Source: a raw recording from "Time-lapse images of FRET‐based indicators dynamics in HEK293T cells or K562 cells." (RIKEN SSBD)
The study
Clustered protocadherins are adhesion proteins involved in neuronal self-recognition. Two separately transfected populations of live human HEK293T cells were mixed and imaged 24 h later. One expresses mouse protocadherin γB2 with the donor mTurquoise2 in extracellular domain EC1, the other γB2 with the acceptor Venus in EC5. Both lack the intracellular domain and have optimized linkers.

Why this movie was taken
It is one of a set of acceptor-photobleaching tests comparing original with optimized linkers and matched with mismatched protocadherin pairs; this is a matched pair. Single confocal plane, 60x, one donor-acceptor contact. Both panels show the same 27.6 x 7.2 µm field: top, cyan, donor (405 nm excitation); bottom, yellow, acceptor excited directly at 515 nm, not a FRET channel. 60 frames, about 1.04 s apart, 0 to 61.3 s. Between frames 10 (9.4 s) and 11 (10.5 s) a brief 515 nm pulse was aimed at an undrawn 2.8 µm circle, 28% from the left and 48% from the top of each panel, to bleach Venus. In this assay, donor brightening there would indicate FRET. Lightly smoothed, 0.046 µm per pixel, fixed contrast per channel, no drift or fading correction; the brightest donor pixels saturate. Temperature unknown.

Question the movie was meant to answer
Does donor signal at the targeted part of the contact change after the pulse, and how do both channels behave there and elsewhere over time?

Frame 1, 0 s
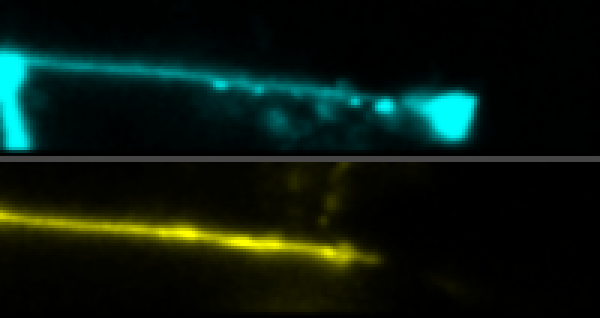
Two HEK293T cells adhere through protocadherin γB2, one displaying the mTurquoise2 version and the other the Venus version. In structural studies of clustered protocadherins, matched molecules from opposing membranes bind antiparallel through EC1-EC4, with EC1 against the partner's EC4. That should bring donor EC1 close to acceptor EC5, perhaps within the roughly 10 nm needed for FRET. Cis pairing on each membrane can extend these bonds into ordered arrays; at HEK293 contacts the related γB4 forms a regular zigzag when its intracellular domain is missing, but not at full length (PMC11830823). Without that domain, γB2 should also report adhesion with little native signalling.

The contact is already established: donor and Venus follow the same line for about 17 µm, the two membranes being too close to resolve. Venus is dense and uneven along it, with brighter patches, one at the target, suggesting clustered γB2 or local membrane folds. Donor along the line is far dimmer than in its own masses at the ends, but puncta and diffuse patches lie on one side, probably vesicles in the donor cell. Those saturated end masses lack comparable Venus, so they are probably unpaired protein in membrane folds or internal stores.

Overlap shows apposition, not FRET. Destroying Venus locally will test whether it was draining donor energy: if so, mTurquoise2 should brighten there, and only there.

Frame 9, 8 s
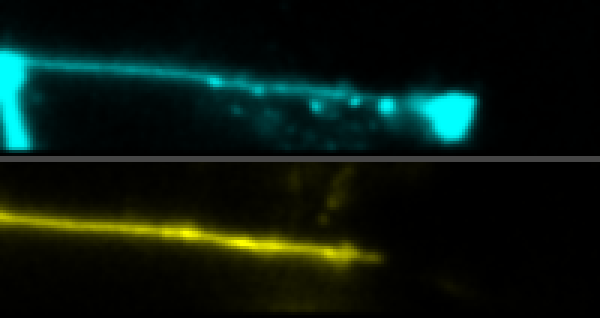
Before the pulse, the adhesion holds steady while the donor cell's internal γB2 pool keeps moving. mTurquoise2 and Venus hold the same line, and Venus's brighter patches stay put, including the one at the target. That fits protein held in a bonded array or in stable membrane folds, although steady brightness cannot rule out molecules exchanging within it. Venus dims slightly at most, probably from repeated 515 nm exposure. Donor at the target shows no clear rise, giving the baseline for the test.

Beneath the contact, a diffuse donor patch breaks up within about 3 s. One small punctum sharpens there by 3-4 s and then stays within about 0.2-0.4 µm while others come and go, and another patch near the membrane sharpens into a compact spot by 7-8 s. These are probably endosomes or secretory carriers moving through the focal plane; the frames show neither fusion nor budding. Faint Venus structures on the opposite side barely move, supporting the Venus cell lying there, although an equally faint Venus haze spreads under the far flank on the donor side, so the two cells may overlap out of plane. Because mobile donor vesicles could mimic brightening, the vesicle-poor target is a cleaner place to look for FRET.

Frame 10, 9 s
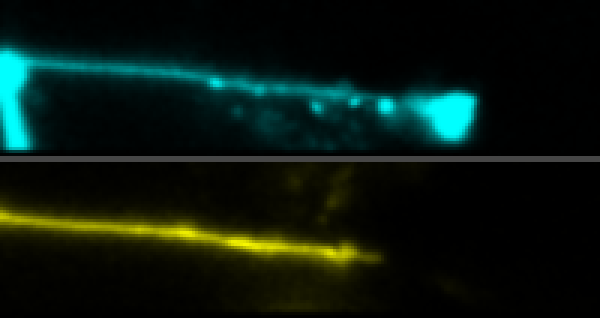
The contact is essentially unchanged in this last frame before the pulse. Venus γB2 keeps its bright patches in place, including the one at the target, and mTurquoise2 there remains a thin, even line with no rise. Any later brightening can therefore be judged against a flat donor baseline, with Venus still intact to act as acceptor.

Motion stays confined to the donor cell's interior. The diffuse γB2 patch beneath the contact spreads and loses its small bright point, and a faint punctum near it disappears, within the one second between frames. Such changes fit carriers drifting through a thin optical section, but are close to frame-to-frame flicker. The brighter puncta on or just under the contact barely move, so these are probably docked or tethered vesicles, or small membrane folds, rather than carriers in transit. All of them lie outside the target.

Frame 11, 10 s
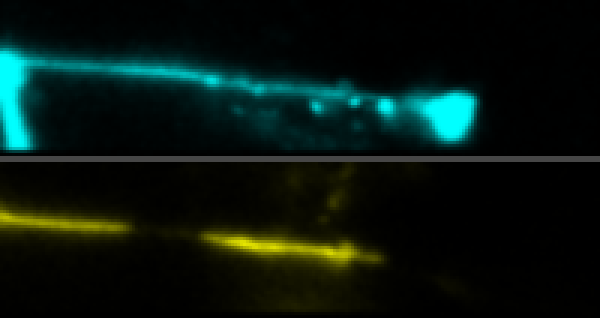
Bleaching destroys about 90% of the Venus fluorescence along roughly 3.5 µm of contact, and mTurquoise2 brightens by about 40% along nearly the same stretch within the same one-second interval. This is the response expected from FRET: with their acceptors gone, excited donors emit energy they had been passing to Venus. It suggests that many γB2 molecules here are bound across the two membranes, with EC1 close to the partner's EC5. The gap is loss of fluorescence, not of protein or adhesion, since the donor line stays continuous.

Donor along the flanking contact, where most Venus survives, rises by less than 10%. A smooth gain over the whole stretch is hard to explain by a vesicle or freshly delivered protein; the bright punctum at the target's edge barely shifts. Two optical artefacts could add to it: bleached YFP turning donor-like, found by some laboratories and not others, and a 10-15% activation of CFP or Cerulean by YFP-exciting light (PMC3072413). In three mismatched contacts of the same set, however, an equivalent bleach lifts donor by only about 2-6%, so neither artefact probably accounts for most of this gain. The gap's sharp edges show little lateral mixing of Venus γB2 so far.

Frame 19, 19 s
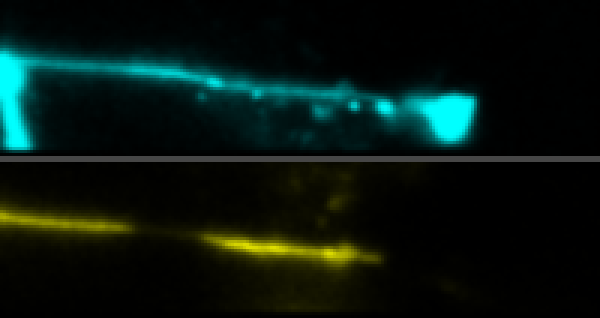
The contact stays in its bleached state: Venus γB2 hardly flows back into the gap, and mTurquoise2 remains raised by about 45% along the matching stretch 9 s after the pulse. The gap keeps its width and nearly its edge steepness, with only a trace of Venus inside, little different from just after the pulse. A freely diffusing membrane protein would usually blur a gap of this size noticeably in this time, so Venus γB2 is probably held in place by trans bonds, cis arrays, crowding or membrane folds. The slow refilling does not single out trans bonding, because two of three mismatched contacts in the same set keep their gaps almost as well. The sustained donor gain fits unreplaced acceptors, but does not show that donor molecules are immobile, since any newcomer there would also lack an acceptor. Photoconverted Venus could persist similarly.

Meanwhile the small donor punctum that had stayed nearly still beneath the contact since about 3 s begins to run: between 14 and 16 s it covers about 2 µm at roughly 1 µm/s, then pauses below the target's edge. That speed suggests a vesicle carried by microtubule motors. It stays clear of the contact line, so it cannot explain the earlier, uniform rise.

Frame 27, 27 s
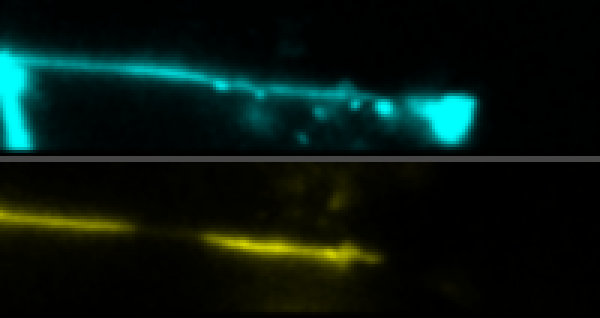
The contact remains locked in its bleached state. About 17 s after the pulse, Venus γB2 has barely re-entered the gap, whose edges have softened only by about a tenth or two of a micrometre, and mTurquoise2 stays raised there, now by about 50%. Slow refilling across this longer interval strengthens the case that Venus γB2 is held with little lateral exchange or fresh delivery, without showing what holds it. Unbleached Venus has lost about a fifth of its pre-pulse level along most of the flanks, probably from excitation and spill from the pulse. Donor there has risen by about 10% at most, too little and too uneven to read as matching FRET loss.

Traffic continues inside the donor cell. The vesicle that had paused below the target's edge fades by about 22 s, probably leaving focus, yet the donor line above keeps its brightness. The bright punctum at the target's edge, still until about 20 s, starts shuttling roughly half a micrometre back and forth along the contact, so it is a mobile body rather than a fixed membrane fold. Deeper in, a punctum drifts roughly half a micrometre away from the contact until 24 s, then partly returns, which suggests tethered movement rather than a directed run. A diffuse γB2 patch gathers beneath the flanking contact from 23 s, perhaps vesicles or a membrane compartment entering the plane; no fusion with the contact is visible.

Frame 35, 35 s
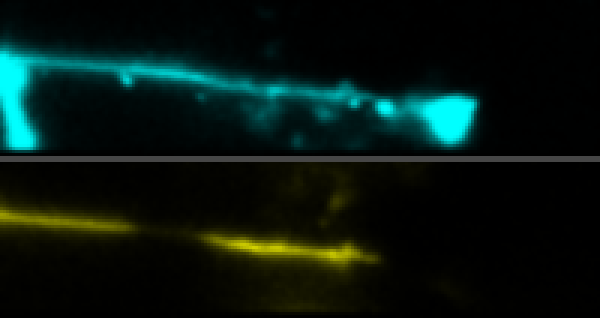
About 25 s after the pulse, the contact still holds its pattern: Venus γB2 has barely refilled the gap, and mTurquoise2 stays raised by about 50% across the same stretch, so the acceptor loss and donor gain still coincide.

The donor cell's vesicles, by contrast, rearrange. The bright punctum leaves the target's edge at 28 s, when a diffuse patch stands almost a micrometre farther along the flank, and both are gone by 29 s. This supports a mobile vesicle, which probably ran along the membrane and out of focus. Fusion is possible, but no lasting local gain in the donor line supports it. Because the raised donor signal survives this loss, the punctum was not producing it.

Near the target's opposite edge, a faint patch at 30 s sharpens by 32 s into a compact punctum that then stays just under the contact, as if a carrier entered focus and became tethered. With no visible path between them, it is probably a different vesicle. A fainter punctum appears deeper beneath the first edge and hardly moves. Farther along the flank, a bright spot stands on the contact by 35 s, where only a weaker spot nearby had marked the line, probably another vesicle at the membrane.

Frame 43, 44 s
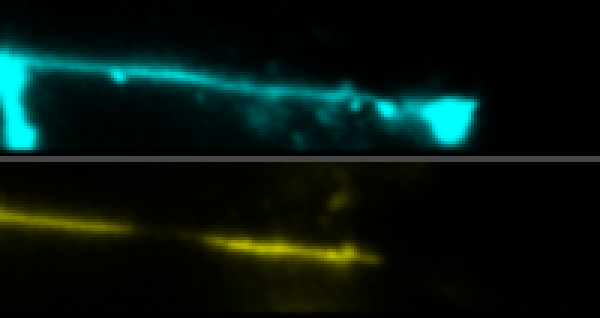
The bleached stretch of contact still resists exchange about 34 s after the pulse. Venus γB2 leaves only a trace in the gap, whose width and edges are nearly unchanged, and mTurquoise2 stays raised over the same stretch, still by about 50%. If fresh Venus partners were replacing the bleached ones, donor should be falling back, and it is not. The persistence alone still cannot separate lost FRET from a stable Venus photoproduct.

The donor-cell punctum that settled under the contact at 32 s now moves. It slides about 0.4 µm away from the target and closes on the membrane, mostly by 39 s and at only about 0.1 µm/s, then nearly stays there and by 44 s lies flush with the line. That slow approach fits a tethered vesicle held in cortical actin better than a motor-driven run. It keeps its compact brightness, so nothing indicates that it has fused and spilled γB2 into the membrane. The bright flank spot holds its place through 41 s, then dims by 44 s without spreading along the line. Near the far donor mass, another round spot lengthens toward that mass, perhaps a tubulating compartment or two vesicles lying close together. On the Venus side, a faint donor-channel spot moves up against the contact by about 42 s, but its identity is unclear.

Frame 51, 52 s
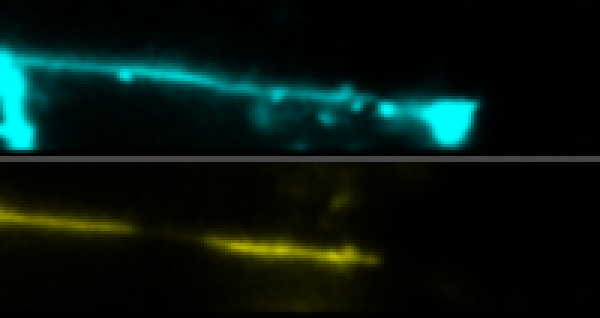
About 42 s after the pulse, the γB2 contact still holds its state: Venus has barely refilled the gap, and mTurquoise2 stays raised along the same stretch. The contact therefore remains far less dynamic than the donor cell's vesicles beside it.

The punctum that had closed on the membrane turns back, sliding about 0.4 µm toward the target between 45 and 52 s at under 0.1 µm/s while remaining compact. Reversal without spreading favours a tethered vesicle over one that has fused; it now sits at the edge of the raised stretch, too small and too far out to account for the rise along its middle. The faint punctum deeper under the other edge, nearly still for about 10 s, moves in: between 45 and 47 s it travels about 1 µm along and toward the contact to lie beneath the target, and by 50-51 s it is lost. Donor in the line above hardly changes, so no delivery is evident.

On the far flank, the spot that had dimmed at 44 s brightens again at almost the same place by 45-51 s, as a vesicle would if it stayed docked and only shifted in focus. The lengthened spot near the far donor mass rounds up, so the earlier hint of tubulation is weakened. A faint donor cloud emerges beside the other mass by 51-52 s, perhaps membrane shifting into the plane.

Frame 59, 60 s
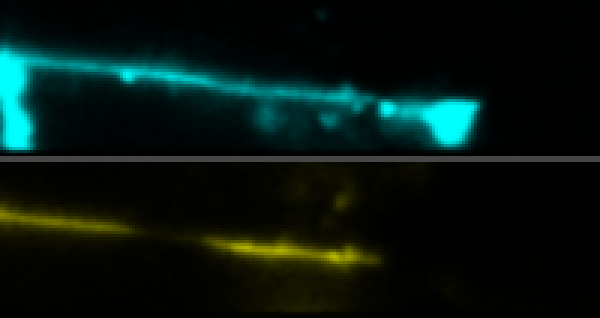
About 50 s after the pulse, the γB2 contact still keeps its bleached state. Venus γB2 leaves only a trace in the gap, and mTurquoise2 remains brighter there than along most of the flanking line, so the local donor gain has lasted to the end of the test. This fits lasting loss of FRET acceptors at a contact where Venus exchanges slowly. The time course alone does not rule out a stable Venus photoproduct, though the small donor steps in mismatched contacts argue against one as the main source.

The donor cell's compartments keep moving. The tethered vesicle near the target stays compact and almost still, but the bright spot on the far flank, present for about 20 s, vanishes between 56 and 57 s; it leaves no raised donor behind, so it more probably left focus than fused. Under the contact outside the target, a diffuse patch travels about 1 µm between 53 and 56 s, then draws back and fades. Beside the near-end donor mass, a faint spot condenses at 55 s, joins the mass at 56 s and is indistinguishable by 59 s: perhaps a compartment merging with it, or a membrane fold retracting. On the Venus side, well away from the contact, a compact donor-channel spot appears at 53 s and, after a short initial shift, stays almost still.

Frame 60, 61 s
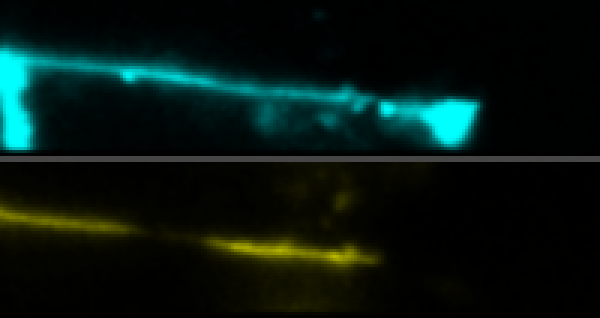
The contact does not visibly change in this last second, so the movie ends with it still in its bleached state. About 51 s after the pulse, Venus γB2 leaves only a trace in the gap, and mTurquoise2 stays raised along that stretch. The tethered vesicle at the target's edge remains compact and in place. Deeper in the donor cell, one punctum under the far part of the contact dims and blurs, but this is no more than the usual flicker of compartments moving through focus.

Over the whole test, donor rose abruptly where Venus was destroyed, without a comparable rise along the flanks, and neither change reversed. This is best explained by FRET between γB2 molecules bound across the two membranes. The comparison in the same set supports it: two other matched contacts rise by about 26-28% at once, three mismatched ones by only about 2-6%, so the gain depends on matching and is not mainly a photoproduct. The lack of Venus refilling is less specific, since two of the mismatched contacts refill almost as slowly. A Venus-only contact bleached the same way would still show how much photoproduct this bleach makes.

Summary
Two HEK293T cells adhere through γB2, probably by antiparallel EC1-EC4 bonds that bring mTurquoise2 on one cell close to Venus on the other. From 0 to 9.4 s both proteins held one shared contact line, with Venus patches fixed in place and donor at the target steady. Between 9.4 and 10.5 s the pulse destroyed about 90% of Venus fluorescence along roughly 3.5 µm, and mTurquoise2 brightened by about 40% over nearly the same stretch. Both changes lasted to 61 s, donor creeping up to about 50%. Corrected for fading, Venus refilled by only about 4% and its edges softened by about 0.3 µm, so γB2 there exchanges slowly. Surviving Venus faded by roughly 25-40% along the flanks over the movie, probably mostly from repeated excitation.

The donor cell's compartments stayed mobile. A punctum at rest since about 3 s ran at about 1 µm/s at 14-16 s; the punctum at the target's edge began shuttling at about 21 s and was gone by 29 s; another settled beside the contact from 32 s, moving slowly back and forth; and a bright spot on the far flank stayed from about 35 s to 56 s. None of these explains the donor gain.

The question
Donor signal does change. It rises within one frame interval, between 9.4 and 10.5 s, along the stretch where Venus is lost, and stays raised at 27, 52 and 61 s while Venus leaves only a trace. The flanks keep most Venus, which fades slowly, and show no comparable step. One flank's donor drifts up by about 15% by the end and the other changes little; the target creeps up similarly with no Venus left to lose, so this drift need not be FRET. The local step is clear, and FRET between paired γB2 is its best explanation, with an apparent efficiency of about 27-29% from display intensities. Two other matched contacts of the set step up by 26-28%, but three mismatched chimera contacts by only about 2-6%, so matching matters, and a donor-like Venus photoproduct or activation of the donor by the pulse can explain only a small part. A few contacts are not a full statistical test, and linker design was not compared.

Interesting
1. Venus γB2 barely refills a 3.5 µm gap in 51 s although it lacks its intracellular domain. Losing that domain may favour order: related γB4 without it forms a regular zigzag at HEK293 contacts, while full-length γB4 does not (PMC11830823). Poor refilling is clear, its cause is not. Two mismatched contacts refill almost as little and a third by about 20%, so trans bonds need not be what holds Venus; cis arrays, crowding, a small mobile pool or membrane folds could. Compare recovery at contacts, on free membrane and with trans- or cis-interface mutants.

2. Faint donor-channel spots lie on the Venus side of the contact through much of the movie. From about 13 s one drifts about 2 µm in 15 s and by 42 s sits against the contact; a compact one appears at 53 s and stays to the end. Moving as bodies over many frames, they are not noise, and they do not follow the Venus structures. They could be donor γB2 taken up by the Venus cell. Confidence is low, since autofluorescent organelles or an overlapping donor-cell edge could look the same. Test with z-stacks, a Venus-cell membrane marker, endocytosis inhibitors and untransfected partners.

3. The saturated donor masses at the contact's ends lack comparable Venus, so unpaired γB2 may accumulate in folds or internal stores beside the bonded zone. The mismatch is clear, the explanation uncertain. Test with surface-only labelling, a membrane dye and three-dimensional imaging.

